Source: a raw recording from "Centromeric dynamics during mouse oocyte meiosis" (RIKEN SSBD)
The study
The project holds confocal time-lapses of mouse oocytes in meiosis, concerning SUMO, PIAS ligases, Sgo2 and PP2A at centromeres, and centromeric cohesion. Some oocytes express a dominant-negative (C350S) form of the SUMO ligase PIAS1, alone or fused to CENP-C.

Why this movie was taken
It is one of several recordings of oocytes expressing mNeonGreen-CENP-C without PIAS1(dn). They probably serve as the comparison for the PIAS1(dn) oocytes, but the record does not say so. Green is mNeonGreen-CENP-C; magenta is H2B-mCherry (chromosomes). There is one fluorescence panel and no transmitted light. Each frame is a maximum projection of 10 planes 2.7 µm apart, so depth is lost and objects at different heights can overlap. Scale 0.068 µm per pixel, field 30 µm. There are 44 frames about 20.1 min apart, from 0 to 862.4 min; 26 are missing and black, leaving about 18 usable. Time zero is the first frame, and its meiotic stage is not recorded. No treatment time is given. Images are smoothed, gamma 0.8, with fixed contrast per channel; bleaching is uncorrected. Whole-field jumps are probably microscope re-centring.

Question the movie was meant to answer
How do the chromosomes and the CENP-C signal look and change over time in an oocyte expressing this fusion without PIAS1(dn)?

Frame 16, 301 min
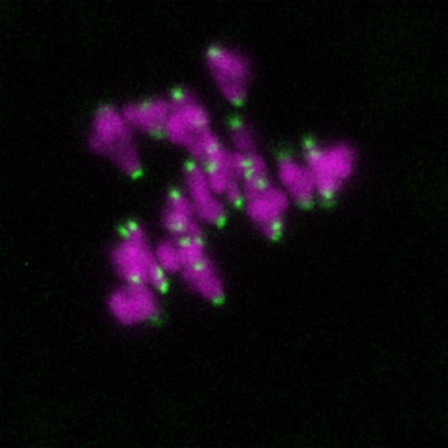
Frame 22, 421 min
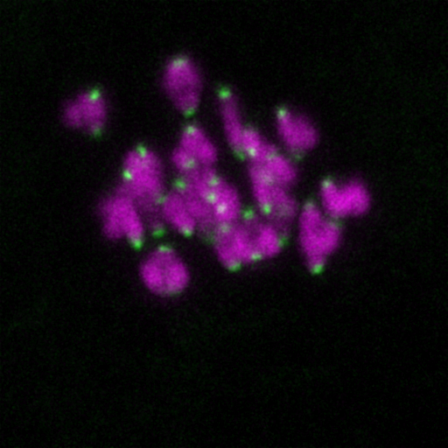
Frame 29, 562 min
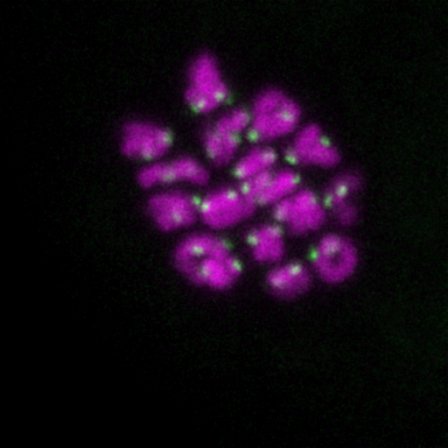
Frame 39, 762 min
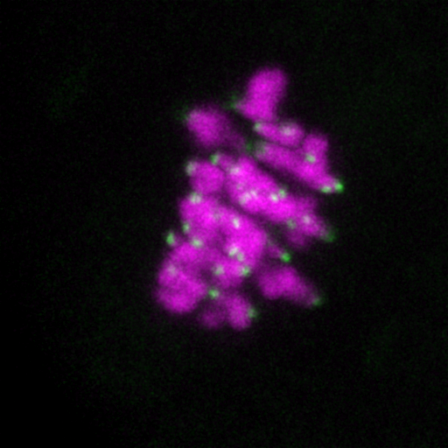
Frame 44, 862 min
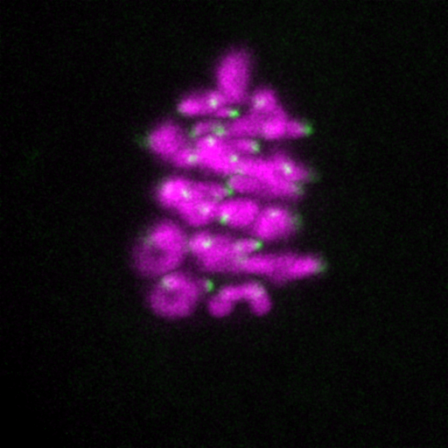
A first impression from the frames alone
A metaphase-like register forms within about 40 min and is fading 20 min later. Frames: at 562 min no rows are visible. At 602 min many homologous centromeres line up in two facing CENP-C rows with arms between them. By 622 min the left/right register is already less clear, and it is not seen again at 762 or 862 min, although bivalents stay stretched and the band gets no wider. Established: a stable plate usually precedes anaphase I. Inference: centring along the spindle and alignment between neighbours may be separable, with each bivalent shifting on its own fibres while bi-oriented. Rotation around the spindle axis could also hide the rows in projection.

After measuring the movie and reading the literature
Brief centromere rows may be only a snapshot
In one frame of one mouse egg cell, 14 of 34 detected chromosome attachment points fit two facing rows, but this is no more than chance gives in my tests, and ordinary chromosome movement or a tilt of the dividing apparatus in a flattened image could make such rows come and go.

The test that would decide this, pair midpoints in 3D against the spindle equator, cannot be run: depth was lost in the projection and there is no pole marker. The 2D tests that could be run went against a statistical claim of rows.

At 602 min the oocyte looks like metaphase I (inferred): bivalents point mostly left-right with centromeres at their ends. One frame of this oocyte shows two facing strings of CENP-C spots around a spot-poor core. The best local fit holds 14 of 34 spots in rows 5.1 um apart with two between them, and at least four bivalents lie outside. Frame 31 is the most row-like main frame by local score and kurtosis, but not by the global index, and random spots do as well in every test. The tests are weak for loose rows, so this does not prove that rows are absent.

Timing is thin. Frames 30 and 33-38 are black; loss rests on one later frame and rows could have returned unseen for 140 min.

The group does not spread. H2B SD along the arm axis is 3.71 um at 562 min, 3.16 at 602, 3.19 at 622 and 2.99 at 862, although CENP-C SD fluctuates, 3.30 to 3.41 before falling to 2.99.

Projection alone could produce the change. Simulated perfect rows lose their two-peaked profile at about 30 degrees of tilt: kurtosis rises from 1.08 to 1.71 while along-axis SD goes from 2.58 to 2.52 um. Rotation around an in-plane spindle axis could not do it; tilt could. Ordinary motion could too: published tracking gives mouse MI plate chromosomes 0.19 um/min and centromeres up to 3.5 um from the equator (PMC6680117). Neither tilt nor motion was measured here; spot matching did not separate 20 from 260 min.

By eye, rows occur in two of three other CENP-C oocytes, L3 and L14. Only L14 has statistical support, nominal p=0.03 in 3 of 21 frames; 0 of 9 L3 and 0 of 5 L6 frames pass, and the local score is not raised in L14 frames 49 and 51. So rows may be a recurrent view of a metaphase-I plate, but a count of oocytes cannot be given firmly. The PIAS1(dn) movie was only viewed.

The record has no results and no source paper was found. Nothing here favours separate control of centring and neighbour register, and nothing excludes it. Original z-stacks at 1-2 min would decide.

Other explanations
1. Ordinary individual bivalent shifts, with or without tilt, ~50%. For: by eye the upper-left string partly persists in frame 32 while the rest is rearranged; published speeds. Against: the best rigid 2D match joins 12 of 34 spots at 20 min and 11 of 34 at 260 min, so motion was not demonstrated.
2. Tilt of the spindle axis alone, ~30%. For: simulation. Against: tilt not measured; H2B did not broaden (3.16 to 3.19 um), though the expected broadening is small.
3. Chance strings picked out by eye, ~15% as the whole cause. For: every test in frame 31 is within its null. Against: frame 31 is the extreme main frame in two measures, the tests are weak for loose rows, and the void lies where bivalent arms should be.
4. Regulated gain and loss of neighbour register separate from centring, ~5%. Needs 3D.
5. Rotation around the spindle axis (first reader's alternative): for an axis in the image plane it leaves position along the axis unchanged, so it cannot hide true rows. Tilt can (geometry).
6. Anaphase: no separation of homologues in the frames seen up to 862 min.

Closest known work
Nearest opened: PMC6680117 (passages). 3D centromere tracking with CENP-C-EGFP and H2B-mCherry in mouse oocytes, mostly meiosis II; Table 1 gives mouse MI values from earlier work: ~4 h congression, ~4 h metaphase, centromere up to ~3.5 um from the equator, speed 0.19 um/min. Same: a plate of finite thickness whose chromosomes keep moving. Differs: no measure of register between neighbours seen in the passages read. Left as new: nothing established; only the untested idea that neighbour register and group centring vary separately.
PMC12214816 (opened, passages): mouse MI chromosome distance from the 3D spindle equator over time; misalignment defined as >5 um. Differs: MPS1 inhibition.
PMC3898714 and PMC5665484 (opened, passages): MI proceeds despite misaligned bivalents. Differ: checkpoint questions.
Kitajima 2011 and Yoshida 2015 were seen only as citations, not opened.

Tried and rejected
Global two-row index: dominated by unaligned bivalents; came out against frame 31. Parallel-curve count: low power at row SD 0.6 um; came out against. Spot-poor band: against in frame 31, weak positive in L14. Local row score: 12 null draws for frames 29, 31, 32, five for other main frames, one per frame in L3 and L14, so those are descriptive. 2D rigid matching: 10-13 matches for every pair at any interval, no discrimination. A check stopped with an error before L14; rerun in a check without nulls. Metrics were chosen in sequence after seeing the frame, so no single p value should be trusted. Not run, no calls left: tilt estimate, pair-by-pair midpoints, scoring of L25.

